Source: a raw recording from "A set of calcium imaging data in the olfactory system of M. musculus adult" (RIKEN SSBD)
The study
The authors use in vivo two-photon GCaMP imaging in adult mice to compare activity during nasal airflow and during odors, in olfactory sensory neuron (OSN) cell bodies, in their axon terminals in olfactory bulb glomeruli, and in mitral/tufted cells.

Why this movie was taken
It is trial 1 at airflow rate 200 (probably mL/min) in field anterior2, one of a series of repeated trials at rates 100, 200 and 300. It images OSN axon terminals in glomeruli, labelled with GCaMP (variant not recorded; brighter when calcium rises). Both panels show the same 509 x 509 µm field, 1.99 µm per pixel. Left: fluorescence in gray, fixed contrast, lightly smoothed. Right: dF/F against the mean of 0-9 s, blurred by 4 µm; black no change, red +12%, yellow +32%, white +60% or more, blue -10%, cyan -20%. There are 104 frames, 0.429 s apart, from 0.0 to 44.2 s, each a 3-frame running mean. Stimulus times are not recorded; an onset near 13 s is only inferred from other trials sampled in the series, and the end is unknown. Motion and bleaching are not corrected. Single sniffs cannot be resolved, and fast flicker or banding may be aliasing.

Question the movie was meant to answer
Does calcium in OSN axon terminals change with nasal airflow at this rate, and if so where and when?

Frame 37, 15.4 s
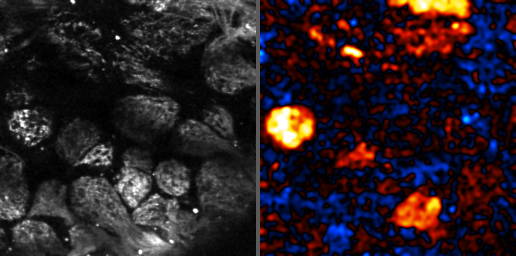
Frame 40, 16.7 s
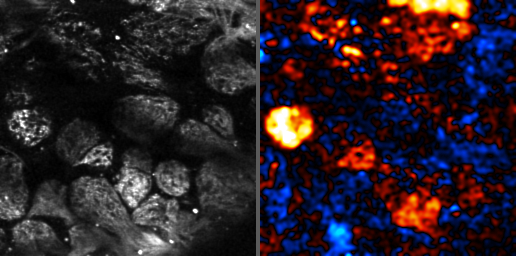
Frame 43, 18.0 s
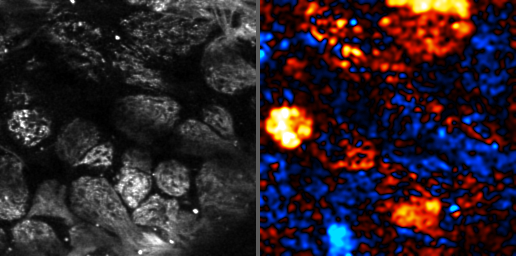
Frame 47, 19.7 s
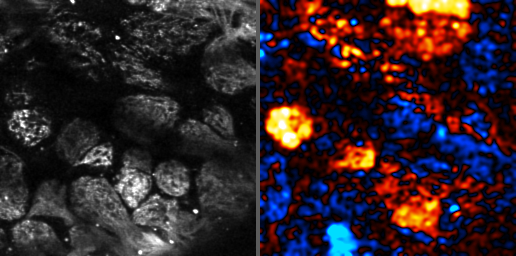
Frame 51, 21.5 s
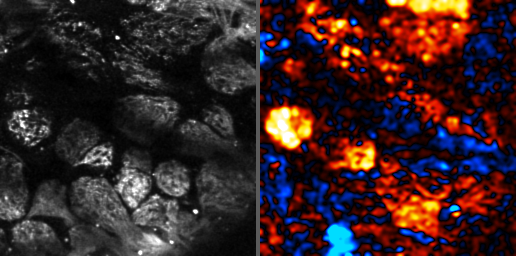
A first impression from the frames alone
One glomerulus loses terminal GCaMP signal during the response and recovers after most active inputs have faded. Seen: darkening starts near 15.0 s, about 1.5 s after the first rises, and fills the glomerulus's outline. It deepens to near the display floor (-20%), so the trough may be clipped. It barely changes during the 22.3 s displacement and recovers from about 26 to 30.5 s. The earlier notes report the same dip in companion trials at three rates. Inference: resting terminal calcium falls, through reduced tonic OSN firing (for example an ambient odor washed out, or a receptor with basal activity being silenced) or through presynaptic GABA-B/D2 inhibition driven by active glomeruli. The lag and late recovery fit either lateral inhibition or slow GCaMP decay from a lower firing rate. A stimulus-locked local focus shift is not excluded. The background does not predict an airflow-suppressed glomerulus.

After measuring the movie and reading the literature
One smell-input glomerulus dims while nasal air flows
In six of six recordings of one patch of a mouse's olfactory bulb, the same single cluster of smell-nerve endings lost about a quarter to a half of its calcium-reporter glow when nasal airflow was probably on and later recovered, though a slight focus change may have added to the dimming in some recordings and the cause is untested.

What is missing comes first. No calcium-insensitive label, axial correction, filtered-air trial or receptor blocker is available, so cause is untested. A focus test with two bright spots beside the glomerulus was run and gave a mixed answer.

Olfactory sensory neurons with the same receptor send axons to the same glomerulus, so its calcium signal sums the activity of one receptor class. Here several glomeruli brighten from about 13.7 s, the presumed airflow onset. One at the lower edge dims instead.

The dimming is seen in 6 of 6 movies. On the unclipped gray channel it averages -25 to -32% at rates 100 and 200 and -46% in the one 300 trial, and it is the strongest decrease among more than a thousand patches in every movie. The adjacent ring changes by 0 to -5%, though the lower-left glomerulus also falls by 9-13% in two movies. The fine axon pattern is scaled down (r 0.93-0.98) and returns (r 0.99).

Focus is the main caution. The nearer spot dims by 14-27% in four of six trials, more when the dip is deeper (r 0.81), and fine contrast drops inside the dip. Part of the effect may thus be axial, and the deeper dip at 300 is not evidence for a rate effect. But in 100_1 both spots are steady and the dip is still -27%; the fit at zero change of the nearer spot leaves about -23%. I put a real calcium fall at about 85%.

The time course is slow: fitted onset 0.6-1.6 s after the active glomeruli, half-recovery near 27 s. This suits a drop in tonic firing seen through slow calcium decay, but firing was not measured, and recovery is slower than the decay fitted for the top active glomerulus.

Lateral presynaptic inhibition predicts a dip that follows excitation. Depth does so across six trials, but hardly without the 300 trial, and cited work argues against interglomerular presynaptic inhibition. I favour a peripheral cause (about 60%): receptor-driven resting firing reduced by flow, by something in the air, or by wash-out. These cannot be separated.

The source paper was not readable, and its Fig. 1D may show this. The nearest opened result is airflow-inhibited glomeruli in honey bees; clean-air suppression of mouse bulb output cells and inhibitory odor responses in mouse sensory glomeruli are also known. What is left as new is one mouse sensory-terminal glomerulus, in one field, dimming with airflow in 6 of 6 trials: a new case of a known kind.

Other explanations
1. Presynaptic GABA-B/D2 inhibition from active glomeruli (about 20%). For: fitted onset lag about 0.6-1.6 s, 15% onset lag 1.3-2.1 s in 5 of 6 (200_2 crosses early on noise); depth follows excitation across six trials (r -0.84 to -0.95). Against: this rests on the 300 trial (r -0.41 to +0.12 without it). McGann 2005, as cited in a paper I opened, found intra- but not interglomerular presynaptic inhibition. No clear early rise preceded the dip, but at 0.429 s frames with 3-frame averaging a brief one would be missed.

2. Stimulus-locked axial shift as the whole cause (about 12%); as a contributor, likely in some trials. For: both reference spots, contrast loss, image-edge site. Against: 100_1; nearby ring pattern kept (r 0.98-0.99); recovery of the same pattern; spot width unchanged. The spots are not proven calcium-insensitive.

3. Haemodynamics, pH, bleaching, chance (about 5%): would not follow one outline and recover in 6 of 6. Blood-volume change was not measured.

4. Display scaling or clipping: excluded.

Within the leading explanation, flow, odor and wash-out are not separable.

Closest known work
Nearest opened: PMC8691435, honey bee antennal lobe: clean airflow excites some glomeruli and inhibits others, reproducibly. Same: airflow-suppressed beside excited glomeruli. Differs: insect; attributed to non-uniform mechanosensitivity and local inhibitory neurons.

PMC6597857 (opened): clean-air inhalation suppresses 21 of 231 superficial tufted and 2 of 89 mitral cells in mouse. Differs: output cells, not OSN terminals.

PMC7335155 (opened): OSN terminals and cell bodies; inhibitory responses easier to detect in glomeruli. Differs: odor, not airflow.

PMC13116878 (opened): glomerulus-specific basal activity; says it allows graded decreases. Differs: nostril plugging lowered group activity, the opposite direction.

Not opened: Inagaki et al. 2020 (title seen), on widespread OSN inhibition; PMC7443284 (tried, unavailable).

Left as new: one mouse OSN-terminal glomerulus dimming during airflow, 6 of 6 trials, not found in the open papers read.

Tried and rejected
Display clipping: rejected. Lateral motion: too small. Whole-effect axial shift: not rejected outright; 100_1 is the clean counterexample, the other trials are mixed. Within trials during the response, the first spot follows the dip (r 0.21-0.85), but not before it (r -0.37 to 0.26), which fits either a locked focus shift or light from the glomerulus reaching the spot. Dose-dependence: dropped. Dip following excitation: depends on one trial. Overshoot (+4 to +8% in 5 of 6): not claimed, since neighbours drift too. Other suppressed sites: upper-right glomerulus in 100_1 (-17%) and left edge (to -11% at 18-26 s, -15% later in 300_3) are weaker and inconsistent. Pixel-cluster maps gave false dark patches in dim tissue, so patch means were used. Decay fits for the left active glomerulus failed in 4 of 6 and were not used.

Could processing have made it? The projection to 8 bits, smoothing, 3-frame averaging and 0-9 s baseline could blur onset by about half a second and shift size slightly; they cannot make a glomerulus-shaped dip in 6 of 6 trials. Averaging does hide sniff-scale events. The detector offset was not subtracted in the display; the residual floor here is about 1 unit against about 60, so it barely alters depth. No raw data were available.

